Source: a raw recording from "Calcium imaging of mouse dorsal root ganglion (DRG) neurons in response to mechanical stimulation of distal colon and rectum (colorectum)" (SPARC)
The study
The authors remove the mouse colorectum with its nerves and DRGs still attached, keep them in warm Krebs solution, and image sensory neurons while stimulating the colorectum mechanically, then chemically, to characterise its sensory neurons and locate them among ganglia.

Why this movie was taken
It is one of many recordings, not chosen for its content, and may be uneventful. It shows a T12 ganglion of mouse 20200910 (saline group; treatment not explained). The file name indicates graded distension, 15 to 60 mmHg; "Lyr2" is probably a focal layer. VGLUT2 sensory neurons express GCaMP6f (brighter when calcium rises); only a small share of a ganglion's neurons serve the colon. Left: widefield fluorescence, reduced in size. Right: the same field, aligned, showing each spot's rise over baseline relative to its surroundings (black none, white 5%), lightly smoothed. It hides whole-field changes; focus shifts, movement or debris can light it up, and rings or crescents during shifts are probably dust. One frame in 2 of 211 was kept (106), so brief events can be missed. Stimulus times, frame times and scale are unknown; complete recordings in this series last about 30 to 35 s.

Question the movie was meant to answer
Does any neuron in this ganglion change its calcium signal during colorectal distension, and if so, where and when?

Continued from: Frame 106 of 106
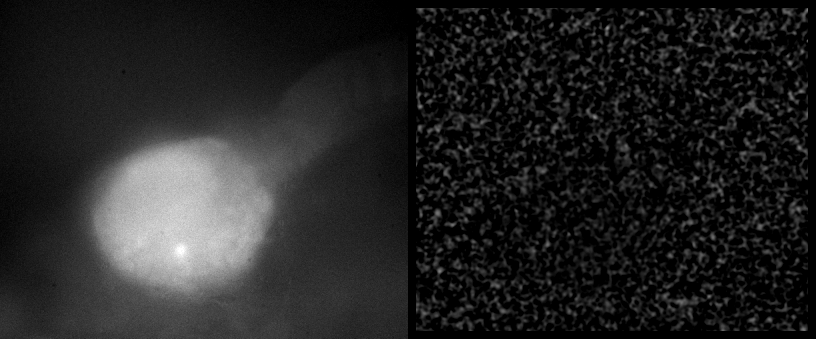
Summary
Colonic afferents turn gut-wall stretch into spikes. Those that invade the soma in the DRG open calcium channels, so GCaMP6f should report a quick rise and slower decay in a few scattered neurons. In this T12 ganglion, no resolved neuron did this strongly or for long across 106 kept frames (roughly 0.3 s apart if the recording is complete).

The packed VGLUT2 neurons kept a resting glow that sank smoothly by about 4%, as bleaching would give. One bright marginal neuron stayed bright, with only a small early excess and weak later ones that went with tissue shifts. Between that cell and the flank, one spot rose to about 2% at frames 20 and 21 and decayed by frame 23. A spot half a soma away rose to nearly 3% at frame 48 and was almost gone by frame 49, and a weaker patch nearby appeared around frames 69 to 71. A suspected neuron at the opposite margin was raised around frames 44 to 58 and 62 to 64, but mostly when the ganglion shifted slightly, together with a speck at a dark dust spot, so movement is its likelier cause.

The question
Possibly, but only weakly. The best candidates are the brief rises at frames 20 to 22 and at frame 48, within the packed somata between the bright marginal neuron and the flank. They are the two strongest soma-sized rises there once the first and last few frames and the bright cell are set aside, and tissue shifts do not explain them. Both are small and short, so chance is not excluded. A recording of another focal layer of this ganglion shows a clear responder about one soma width away, raised for about 15 frames (some 5 s). This supports colonic input to this part of T12 and shows that a sustained response would have been visible here; there was none. Without pressure times, the brief rises cannot be tied to distension, and the movie cannot exclude bursts between kept frames or deeper neurons diluted by out-of-focus glow.

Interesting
1. The bright marginal neuron stays far brighter than its neighbours from frame 1 to 106. It could be injured, tonically active or rich in indicator. I am sure of the brightness, not the cause; its centre is at the top of the display range, and it begins about 1% above its baseline and sinks over nine frames. A co-expressed calcium-insensitive reporter, an injury marker such as ATF3, and tetrodotoxin (allowing for resistant channels) would help separate these.

2. The brief rises at frames 20 to 22 and 48 lie close together, near the responder of the other layer. One rapidly adapting afferent, or two neighbours, firing a few spikes would fit: GCaMP6f can resolve single spikes in DRG somata [PMC6513768], and splanchnic muscular afferents adapt faster than pelvic ones [PMC6288476]. My confidence in firing is moderate for frames 20 to 22 and low for frame 48. Full-rate imaging at several focal depths, with a pressure trace and repeated distensions, would test it.

3. The resolved neurons show no large spontaneous transients, so resting discharge is probably low or too sparse to load somata. I am moderately sure of the absence of large transients, less so of its meaning. Longer baselines, simultaneous nerve recording, and a final KCl or capsaicin challenge would show whether these cells are viable and can respond.

